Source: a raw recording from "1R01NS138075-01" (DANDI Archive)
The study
The authors imaged calcium activity of anterior cingulate cortex neurons in mice, with behaviour recorded, over five days of mirror exposure, to ask which neural circuit mechanisms underlie a mirror-induced self-directed behaviour.

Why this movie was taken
It is one of many sessions in that collection and was not chosen for what it shows, so it may be uneventful. An adult C57BL/6J mouse (sex not recorded) moved freely with a head-mounted Inscopix nVista one-photon miniature microscope. GCaMP6f brightens as calcium rises in active neurons. Left: fluorescence at one fixed contrast. Right: the same field as change from baseline, after light smoothing and subtraction of diffuse background and each pixel's median in this clip, so steady signal is removed. The excerpt lasts 59.45 s, from 33 min into a 37 min recording: 171 frames, each averaging 7 raw frames (about 20 per s), about 0.35 s apart. Motion and bleaching were not corrected. The scale is not recorded, and the picture may be rotated or mirrored. The file does not mark when the mouse faced the mirror, and behaviour is not shown. The field looks unlike that of other sessions filed under this mouse, so its identity is uncertain.

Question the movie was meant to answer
Does fluorescence change in this field during the clip, and if so where, when and for how long?

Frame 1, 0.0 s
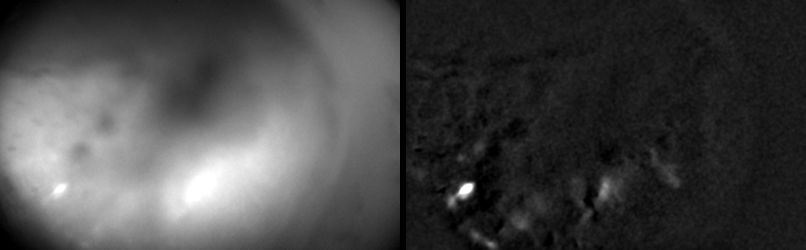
Neurons of the mouse anterior cingulate cortex, a midline frontal area tied in other work to action monitoring, pain and social signals, should be the cells here, although this field's identity is uncertain. When such a neuron fires, voltage-gated channels admit calcium, which binds GCaMP6f and brightens it; pumps and exchangers then clear the calcium. A brief burst usually leaves a transient decaying over about a second or less, so a signal lasting many seconds would imply repeated firing or slow clearance. The recording asks which cells become active in a freely moving mouse, when and for how long, without telling us what the animal is doing.

At the start, one compact, slightly elongated source, probably a soma with perhaps a stub of process, is already far above its own median and stands out even in the raw fluorescence, so its calcium is probably high now; its onset predates the clip. Fainter, blurred patches nearby could be deeper neurons or neuropil, while paired bright and dark edges suggest small tissue shifts. The broad glow beside the cell largely vanishes after subtraction, so it is mostly steady background. Dark spots and bands may be blood vessels absorbing light. The rest of the field shows no clear activity.

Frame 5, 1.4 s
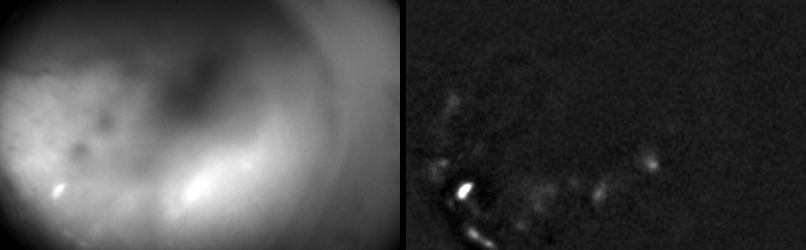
A second neuron probably fires a short burst at the far end of the broad glow. A round source there is faint at 0.3 s, clear by 0.7 s even in the raw fluorescence, and slightly dimmer by 1.4 s. It brightens in place while the paired bright and dark edges around it fade, so calcium entry explains it better than tissue movement, although the tissue was still settling when it appeared. A rise within one or two frames fits spike-driven calcium entry, and the dimming may be the start of clearance. The soft halo is probably scattered light or out-of-focus processes.

The first cell stays bright throughout, so its calcium has been high for at least 1.4 s, longer than one brief burst usually lasts; repeated firing is the likelier cause. The lower end of its elongated body starts dimmer than the upper end and brightens between 0.0 and 0.3 s, so the shape may hide two overlapping cells rather than a soma with a stub. The elongated pair near the field's edge also persists. Weak patches beside the first cell at 1.4 s are too new to call activity.

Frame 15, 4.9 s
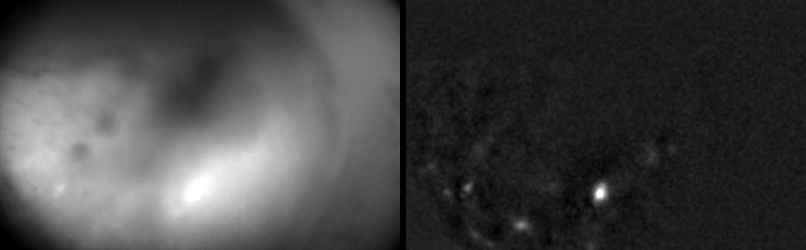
Activity passes from one small set of neurons to another. The first body's calcium falls steadily from 1.4 s, leaving only a faint remnant by 4.9 s, when it has almost gone from the raw fluorescence too. Its two ends part ways: the lower end has nearly gone by 3.5 s while the upper end still keeps more than half of its displayed brightness, which fits two overlapping cells better than one. A decline over about 3.5 s is slow for GCaMP6f after one burst, so firing probably tapered off, although a large calcium load could also clear slowly. A small separate spot nearby becomes visible by 4.9 s. The edge pair fades as well.

Meanwhile a neuron within the broad glow, faint at 1.4 s, brightens by 2.4 s and stays high through 4.9 s, which suggests repeated firing. Another, nearer the field's edge, rises more gently until about 3.8 s and then levels off or dims slightly. The second cell has dimmed by 2.1 s, confirming a brief transient, while a separate neighbour brightens and fades by about 3.8 s. These staggered, opposite changes argue against a shared focus shift or tissue movement.

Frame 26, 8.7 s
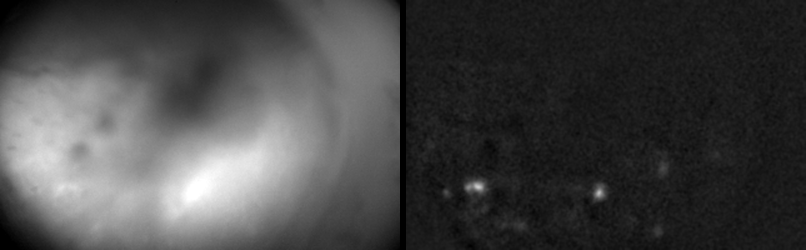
Activity passes to another pair of sources as the neuron in the broad glow winds down. That neuron is brightest around 5.2-6.3 s and stays very bright until about 6.6 s, then dims to no more than about 60% of its peak by 8.7 s, when it is still plainly raised. Its calcium has now been high for some seven seconds, and the fall has already lasted about two seconds, slow for GCaMP6f after one burst. Its firing therefore probably thinned out rather than stopped at once, though slow clearance of a large load could contribute. The gently rising neuron nearer the field's edge also fades almost to background.

From about 7.3 s, two adjoining sources on the mottled side of the field brighten together, the brighter still rising at 8.7 s, when they also show in the raw fluorescence. The dimmer one sits where the first cell's remnant had lingered, so it is probably that cell firing weakly again beside a new neighbour. Tissue movement is an unlikely cause, because surrounding speckle had already quietened by 7.0 s. At the far end of the glow, a weak patch peaks at 8.4 s and is already fading at 8.7 s; another beyond the glow at 8.7 s is too new to judge.

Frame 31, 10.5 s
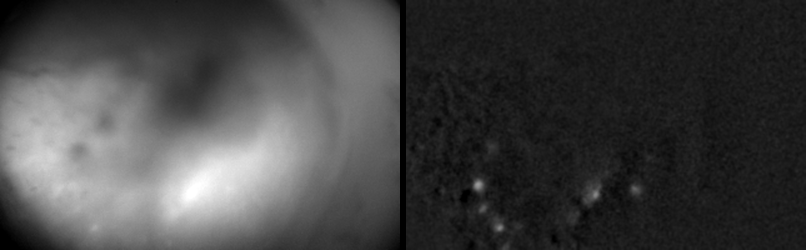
The two adjoining sources on the mottled side part ways, so they are more likely two neurons than one cell with a process. One fades by 9.4 s, while its partner peaks around then as a round soma and dims by 10.5 s. This split comes while the surrounding speckle is quiet, so it probably reflects separate firing. The partner's calcium has been raised for about three seconds, which suggests more than one burst.

Below it, another small source strengthens gradually from 9.1 s, peaks near 10.1 s and shows in the raw fluorescence, probably a further neuron becoming active. A second small source, between the two, is just emerging at 10.5 s. The neuron in the broad glow keeps dimming until about 9.8 s. The weak patches beyond the glow fade early; a diffuse source that appears at the glow's far end around 10.1 s lies more than a cell's width from the earlier patch, so it is probably different tissue. A compact new source near it appears at 9.8 s, peaks about 10.1 s and dims, consistent with a brief burst.

From 9.8 s the tissue shifts: speckle and dark edges return, so the glow neuron's apparent broadening and the faintest new spots are not secure evidence of calcium entry.

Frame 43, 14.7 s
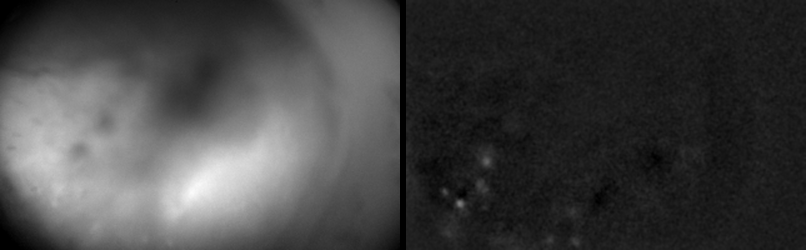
Activity concentrates in a cluster on the mottled side while the neurons of the broad glow fall quiet. A new neuron in that cluster appears faintly at 11.9 s, climbs to a peak around 12.9-13.3 s, when it shows clearly in the raw fluorescence, then fades but remains visible at 14.7 s. Calcium building over more than a second suggests several bursts rather than one. Its rise continues after the tissue speckle quietens, so movement is an unlikely cause. A smaller spot beside it follows a similar course, perhaps a neighbour or process.

The round soma active earlier dims slowly and blurs, perhaps overlapping a deeper cell. The small source that peaked below it around 10 s has nearly gone by 11.9 s, and the one between them takes over, peaking around 11.5-11.9 s and nearly gone by 14.0 s; they are separate cells firing in turn. Another source above them emerges at 14.0 s and strengthens by 14.7 s.

The neuron beyond the glow brightens again at 11.9-12.6 s, suggesting a second burst, then disappears. By 14.0 s parts of the glow sit below their median, consistent with reduced activity, though a focus or background change could contribute.

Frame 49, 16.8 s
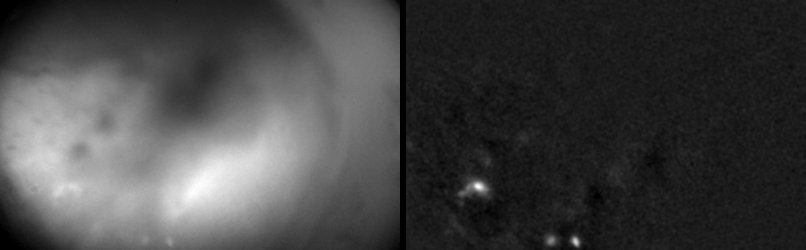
Two sites become strongly active in turn. First, two neighbouring neurons at the field's edge, faint at 14.7 s, brighten together from 15.0 s to a peak near 15.7–16.1 s, then dim slightly. Their matched rise suggests shared input, though coincidence is possible. They stay in place and show in the raw fluorescence, which favours calcium entry over movement.

Within the mottled cluster, a soma brightens from 15.7 s and is still climbing at 16.8 s, so firing probably continues. It lies where the blurred source was fading, and so may be the earlier cell bursting again. By 16.1 s a curved tail lights up beside it, reaching a spot that had been below its median, then dims by 16.8 s as the soma brightens. The tail could be a dendrite or a chain of overlapping neighbours; its separate decline slightly favours neighbours.

The cluster's previously bright neuron decays by 15.7 s, and the source above it fades more slowly. Weak, diffuse patches in the glow come and go without a clear cellular event.

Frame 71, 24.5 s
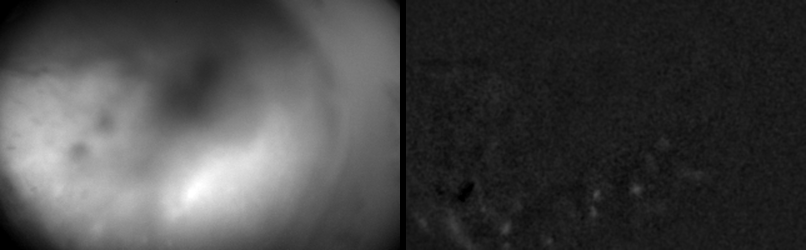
The strong activity of the mottled cluster winds down, leaving weaker, scattered events. Its bright soma peaks around 17.5-17.8 s, then declines to a remnant by 22.0 s and is gone by 24.5 s; it takes about two seconds to lose half its signal. That slow fall suggests tapering firing, perhaps with slow clearance. The curved tail goes first, and its site drops below its median while the soma is still visible, strengthening the case for a separate neighbour. Such a deficit can mean a cell that is active for much of the clip has gone quiet; a focus change is less likely because it is so local. The edge pair also fades, one member outlasting the other.

At the far end of the glow, a round neuron lights up within one or two frames at 17.5 s, is nearly gone by 20.6 s and returns at 22.7 s, consistent with two separate bursts. It lies about two cell-widths from the cell that burst in the opening second, too far for tissue movement to bridge, so it is a different neuron. Another source partway along rises more gently and peaks near 18.9 s. A weak elongated source below the cluster persists for several seconds, perhaps a process. By 24.5 s a dark patch in the glow has disappeared and small spots appear nearby, possibly renewed firing there.

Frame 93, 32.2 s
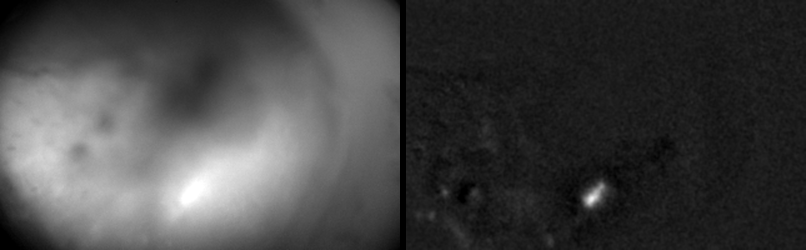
The glow regains strongly active neurons after a quiet spell. At 25.9 s a band there sits below its median; from 26.2 s a small round source lights up within it, close to where the glow neuron of the opening seconds fired and perhaps the same cell. It holds a fairly steady level, while from about 28 s a second source close beside it climbs to become the brighter by 31.5 s, so the signal looks elongated. The second source is still rising at 32.2 s, when it is also plain in the raw fluorescence. Their separate time courses favour two overlapping neighbours over a process and its soma, and calcium building over several seconds implies sustained or repeated firing. The speckle at 28.3 s marks tissue movement, but the rise continues after it quietens, favouring calcium entry.

Elsewhere activity is briefer. In the mottled cluster, a neuron on the edge side of the persistent dark patch rises from 26.2 s, peaks near 27.3 s and fades over about two seconds. A soma on the patch's other side is bright at 29.7 s and nearly gone by 32.2 s, while two small edge sources follow a similar course. Spots at the glow's far end come and go, and that end dips below its median by 32.2 s, probably because its cells have gone quiet.

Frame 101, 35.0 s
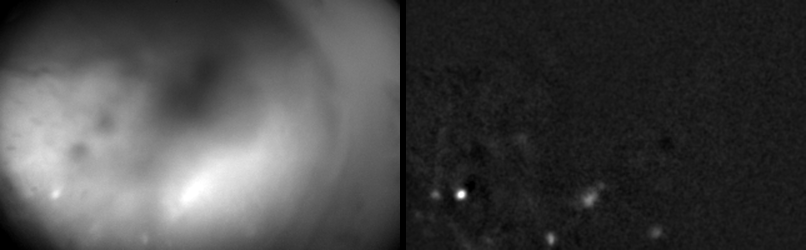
A neuron in the mottled cluster fires strongly while the glow neuron winds down. Its soma is faint at 33.2 s, sharp by 33.6 s and peaks at about 34.3-34.6 s, standing out in the raw fluorescence too; by 35.0 s it is already about a fifth below its peak. A climb lasting more than a second suggests repeated spikes rather than one brief burst, and clearance has begun by the end. It lights up where the dark patch had been at 32.2 s, which supports reading that deficit as a quiet spell in a cell active elsewhere in the clip: the place is where the lower end of the opening body shone. A dark area remains just beside it, perhaps a silent neighbour or a subtraction effect.

The glow neuron dims from 32.5 s to a little under half its brightness by 35.0 s, again too gradual for a single burst's decay. A compact source at the field's edge strengthens by 33.2 s, peaks near 34.3 s and stays raised. Another beyond the glow emerges at 34.6 s and is brighter at 35.0 s. These opposite, staggered changes favour separate firing over a shared focus shift.

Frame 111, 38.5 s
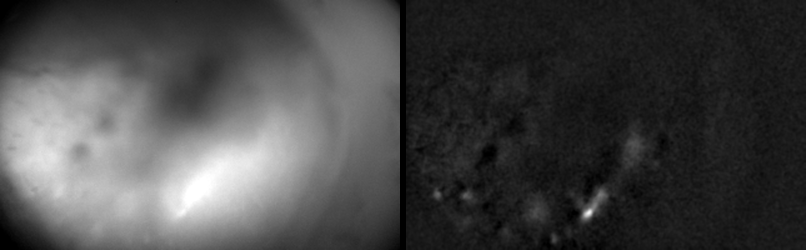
The mottled cluster winds down as activity resumes in the glow. The cluster's very bright soma, already falling at 35.0 s, has lost half its peak by about 35.7 s and is a weak remnant by 36.7 s, a fall over about two seconds that suggests its firing tapered off. Its neighbour nearer the edge instead brightens until about 36.0 s before fading, then rises again modestly at 38.5 s, so the two probably fire separately. The compact edge source declines gradually too, while the neuron beyond the glow is gone by 36.0 s, consistent with a brief burst.

In the glow, the diffuse remnant lingers until tissue movement disrupts it at 36.7 s. An elongated source is present at 37.4-37.8 s, when speckle is quieter, and a sharp bright tip emerges at its lower end by 38.1 s, before the tissue moves again, so calcium entry is the better reading. By 38.5 s the tip is also visible in the raw fluorescence. It lies more than a cell's width from the source that was brightest at 32 s, so it is probably another neuron overlapping the earlier pair. A diffuse patch farther along also begins at 38.1 s; it is too strong for the small sideways shift to create, though a focus change could. Another blurred patch, between cluster and glow, grows from 37.4 s, perhaps deeper activity.

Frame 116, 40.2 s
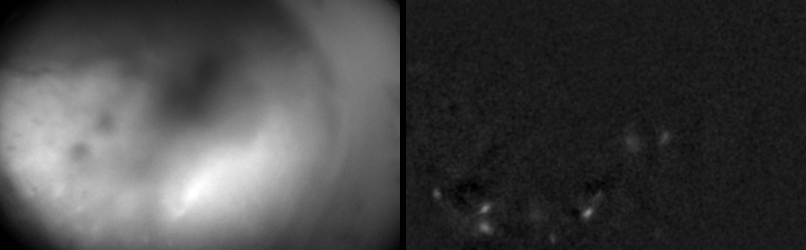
Activity passes from the glow back toward the mottled cluster. The elongated glow source stays sharp as the speckle quietens by 39.2 s. It then dims, the tip halving in about 1.4 s after its peak near 38.8 s and its tail fading almost completely while the tip remains. That could be a soma clearing its calcium more slowly than its process, but overlapping cells are likelier because the tail lies where the glow neurons fired earlier. The diffuse patch farther along also outlasts the movement, peaking around 38.8-39.2 s before fading; its blur suggests deeper cells or neuropil. The blurred patch between cluster and glow declines too.

Meanwhile, two neighbouring neurons in the cluster become active at different times: the lower brightens gradually from 39.5 s, while the upper appears distinctly only at 40.2 s, probably a fresh burst. At the far end of the glow, a small source emerges at 39.9 s and strengthens, within about half a cell-width of the neuron that burst at 17.5 and 22.7 s and perhaps that cell again. With the speckle quiet, tissue movement is unlikely to explain these rises.

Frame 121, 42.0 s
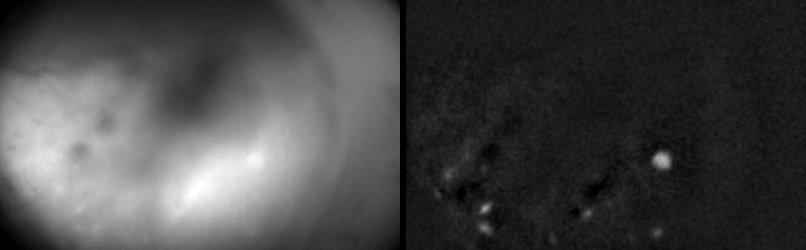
A neuron at the far end of the glow fires strongly and probably repeatedly. Its round soma is barely detectable at 40.6 s, clear by 40.9 s, and keeps brightening through 42.0 s, when it also stands out in the raw fluorescence. Calcium building for more than a second without decline suggests spikes are still adding calcium faster than the cell clears it. The soma stays compact and in place, so the speckle returning on the mottled side at 42.0 s is unlikely to explain it. It is centred about a cell's width from the one that burst there in the opening second and looks broader, so it is probably a different, perhaps deeper, neuron.

The small source just beside it fades as the soma rises, consistent with a separate cell's brief burst; the diffuse patch nearby also declines. The glow's elongated source shrinks to a weak tip, and the adjoining tissue stays below its median, probably reflecting quiet cells there.

In the mottled cluster, the upper neuron strengthens until about 40.9 s, then dims modestly, while its lower neighbour stays raised. A weaker source near the lower field edge appears at 40.9 s and persists, in the same place as the one that fired beyond the glow near 35 s, so it is probably that neuron again.

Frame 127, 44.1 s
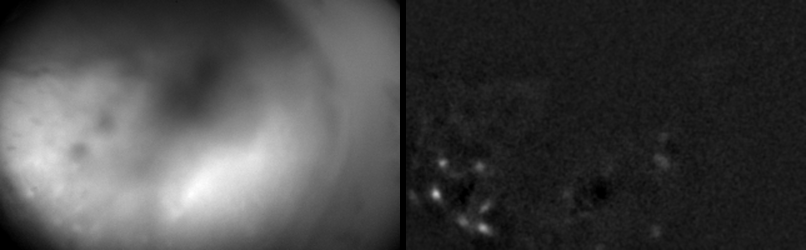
Several neurons of the mottled cluster become active one after another as the far-end glow neuron winds down. A soma near the field's edge, faint at 42.0 s, is bright by 42.7 s, peaks around 43.4 s and has dimmed only slightly by 44.1 s. A neuron above it stands out at 43.4 s, and another across the dark patch emerges at 43.7 s and strengthens. Speckle marks tissue movement at 43.0 s, but these signals persist or grow once it quietens, favouring calcium entry. The staggered onsets could reflect loosely shared input, though chance overlap is possible. The dark patch among them predates their rise, so it is not simply produced by their brightness; a quiet cell remains plausible.

Lower in the cluster, the elongated upper neuron fades while its lower neighbour brightens until about 43.0–43.4 s, supporting separate firing, and a weaker source appears alongside.

The far-end soma declines from 42.7 s to a faint remnant, suggesting its repeated firing has ended. The glow's elongated tip also disappears.

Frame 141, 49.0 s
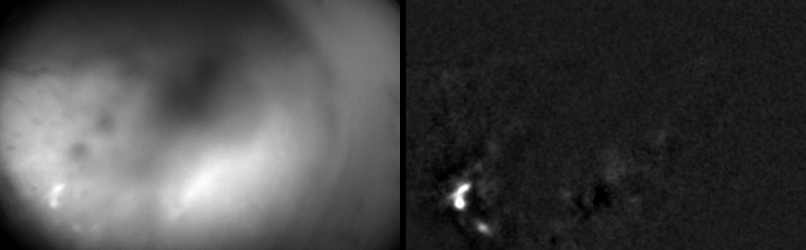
A soma in the mottled cluster, just below the dark patch, fires increasingly strongly while its neighbours fall quiet. It is faint at 45.8 s, clear by 46.5 s, dips slightly at 47.2 s and recovers by 48.3 s, suggesting separate bursts. It lies exactly where a neuron fired around 13 s, so it is probably that cell again. From 48.6 s its calcium surges, and an elongated arm, weakly visible at 48.3 s, lights up across the dark patch. By 49.0 s both are obvious in the raw fluorescence, so the speckle of tissue movement cannot explain them. The arm could be the soma's dendrite, but it covers two places that were bright earlier while the soma was quiet: the upper end of the opening body and, by 49.0 s, the round cell of 34 s. Previously quiet neighbours joining in is therefore the likelier reading. The darkening around them may partly come from background subtraction.

The edge soma and the upper two neurons fade gradually, while the lower neighbour peaks around 46.5-47.2 s before dimming. At the glow's far end, an elongated signal brightens at 44.8 s and is nearly gone by 47.2 s. A small source beside the glow's dark patch brightens at 47.2 s, then fades, probably a short burst.

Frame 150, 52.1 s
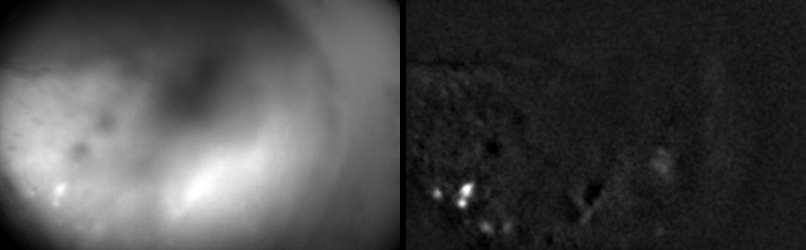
The intensely active group in the mottled cluster passes its peak and starts clearing calcium. Soma and arm stay very bright through 50.0 s, then dim from 50.4 s, the soma losing half its signal in about two seconds, which suggests tapering firing. The arm then breaks up. Its middle goes dark between 51.4 and 52.1 s, leaving a narrow gap, while its far end becomes an oval body that stops fading and rises again from 51.8 s, until it is at least as bright as the soma by 52.1 s. A dendrite brightening while its soma dims would be unusual, so the evidence now leans toward neighbouring neurons; the middle may be a third, where the round cell of 34 s sat. The darkening around them fades in step with the first decline, supporting a subtraction effect.

Nearer the edge, a small source, barely visible at 51.1 s, is distinct by 51.8 s, probably another neuron starting to fire. Below, the lower neighbour declines while a weaker source appears beside it. A diffuse patch at the glow's far end also rises from 51.1 s, perhaps deeper cells. These signals precede the tissue movement at 52.1 s, which probably explains the new dark spot and the paired edges in the glow.

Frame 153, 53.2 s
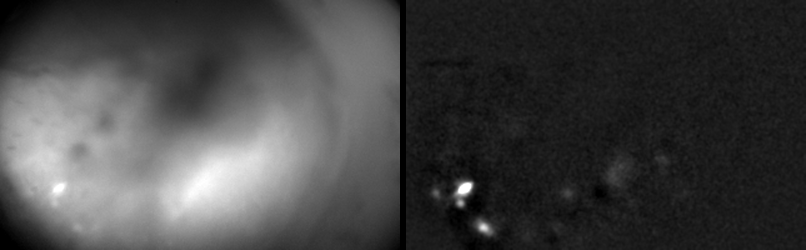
The intensely active group in the mottled cluster splits: the oval body keeps rebrightening while the round soma keeps clearing calcium. The oval body climbs through 52.5 s and is dazzling by 53.2 s, also in the raw fluorescence, while the soma beside it fades steadily. A dendrite brightening this strongly as its own soma dims would be unusual, so two neurons with partly shared activity now look much more likely than a soma with its arm. The oval body also matches the upper end of the opening body in place and shape, so it is probably that neuron firing again.

Lower in the cluster, a neuron that was weak at 52.1 s, probably the lower neighbour seen declining earlier, strengthens through 53.2 s, suggesting renewed bursts; the weaker source beside it fades. The small edge source dims over about a second, consistent with a brief burst.

In the glow, the far-end patch fades as another diffuse patch nearer the middle grows and outlasts the tissue movement, perhaps deeper cells or neuropil. The dark spot in the mottled area vanishes as the speckle quietens, supporting displacement rather than a silenced cell.

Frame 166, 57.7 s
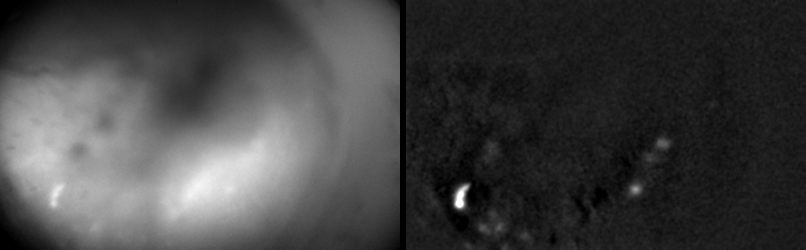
The intensely active group in the mottled cluster trades places: the oval body clears calcium while its round neighbour fires again. The oval body stays very bright until 53.9 s, then loses about a third of its signal by 55.3 s. At 56.0 s the gap between the two fills abruptly, and by 56.7 s the round soma has surged; it stays bright through 57.0 s before easing slightly. The gap fills just where the round neuron of 34-35 s fired while the soma was silent. In cortical layer 5 neurons almost all apical dendritic events are also visible in the soma (PMC6974354), so a third neuron firing there explains the curved arm more simply than the soma's own dendrite, although a thin process lying over it remains possible. The near-synchronous onset of this neuron and the soma suggests shared drive.

Lower in the cluster, the lower neighbour fades as a source beside it brightens from 55.3 s to a peak at 56.0 s and then dims, suggesting separate firing.

At the far end of the glow, two compact sources brighten between 57.0 and 57.7 s. One shows in the raw fluorescence, so calcium entry is likely despite returning speckle. The blurred patch above the cluster brightens only when the tissue is displaced, at a place that darkens when the displacement reverses, so movement explains it.

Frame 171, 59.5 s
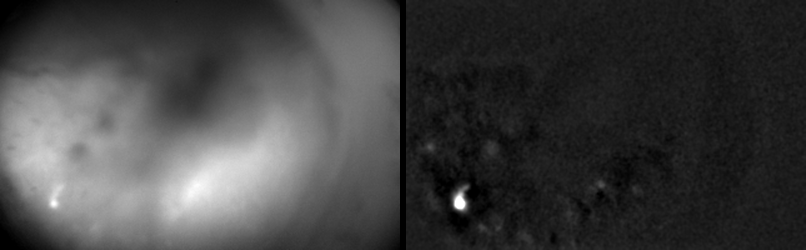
The round soma in the mottled cluster fires again as its curved arm clears calcium. The soma eases until about 58.1 s, then climbs to the end of the clip, reaching the highest level this cell has shown, and it looks sharper in the raw fluorescence. The arm fades meanwhile: its far part, on the oval neuron's site, has almost gone by 59.5 s, while the part nearest the soma falls more slowly and is left as a short stub. Two neighbours going quiet at different rates fit this well; a dendrite clearing faster than its soma remains possible.

At the glow's far end, the outer neuron fades by 58.4 s and the inner one more gradually by 59.5 s, consistent with brief bursts ending. A small source beside the glow's dark patch emerges at 58.4-58.8 s and persists, perhaps a new burst, though the adjoining dark edge leaves displacement possible. The blurred patch above the cluster lasts while the tissue remains displaced, so it is better explained by movement than by deeper activity. A spot near the edge at 59.5 s is too new to judge.

The clip ends with staggered activity still under way; its link to behaviour is unknown.

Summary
Neurons presumed to lie in the anterior cingulate cortex admit calcium when they fire, brightening GCaMP6f, then pump it out. Over 59.5 s, small sets of cells became active at staggered times, in a mottled cluster and along a broad glow. One elongated body, probably two overlapping cells, was already bright at 0.0 s and faded by 4.9 s. A glow neuron was raised from about 1.7 to 9.8 s, brightest near 6 s, and activity then moved into the cluster (9-18 s). After a weaker spell, two adjoining glow neurons built up from 26.2 to 32.5 s, followed by a cluster neuron peaking at 34.3-34.6 s. A far-end glow neuron peaked around 42 s. The cluster was most active late: a round soma and an arm beside it at 49-50 s, an oval body at 53-54 s, then the soma and arm from 56 s, with the soma climbing to its highest level at the end. Slow climbs and gradual falls suggest repeated, tapering firing, though slow clearance may contribute.

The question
Yes, in part. Fluorescence clearly changes, mainly in compact sources in the mottled cluster and along the glow, while most of the remaining field shows no clear activity. Brief events last about one or two seconds; sustained ones last several. Compact sources are secure: the tissue moves by only about half a pixel, against cell widths of roughly 8 to 16 pixels, and such shifts alone would produce only a small fraction of their brightness. Opposite, staggered changes also argue against a shared artefact. Blurred patches could still reflect focus changes or neuropil, and one above the cluster simply follows the tissue's movement. The brightest events exceed the display range, so their peaks cannot all be ranked. First and last events are cut off by the clip, so their durations are minimums. Cell counts, brain identity and any link to the mirror remain unresolved.

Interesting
1. The late cluster group is probably three neurons packed side by side. Each place was active at times when at least one of the others was quiet: the round soma at 13 s, the middle cell at 34 s, the oval body in the opening seconds and at 53 s. At 49-50 s they were bright together, and at 56 s the soma and middle cell rose together, which suggests partly shared input. I am moderately confident, because part of the arm could still be a dendrite. Source separation over the whole recording, or two-photon imaging of the same cells, would test it.

2. The same few cells recur. The oval body matches the upper end of the opening body, and the soma at 47-59 s matches the neuron of 13 s, each to within about two pixels, so a small recruited group could carry much of this field's signal. Confidence is moderate to high that the sites are the same cells within this minute, but low that they dominate the session. Tracking registered cells through the whole recording, against time-shuffled activity, would test it.

3. Calcium signals fall slowly here. Measured in the same way, the median time to lose half the peak is about 1.6 s (16 sources), against about 1.05 s in three other sessions, two of them filed under this mouse. Longer firing is a likely cause, and GCaMP6f decay itself slows after trains of spikes (PMC12045362), but heavy indicator expression or poor cell health is possible; confidence is moderate, since one minute was compared per session. Simultaneous electrical recording and calcium imaging would separate these, and synchronised behaviour video would show whether long events accompany particular actions.

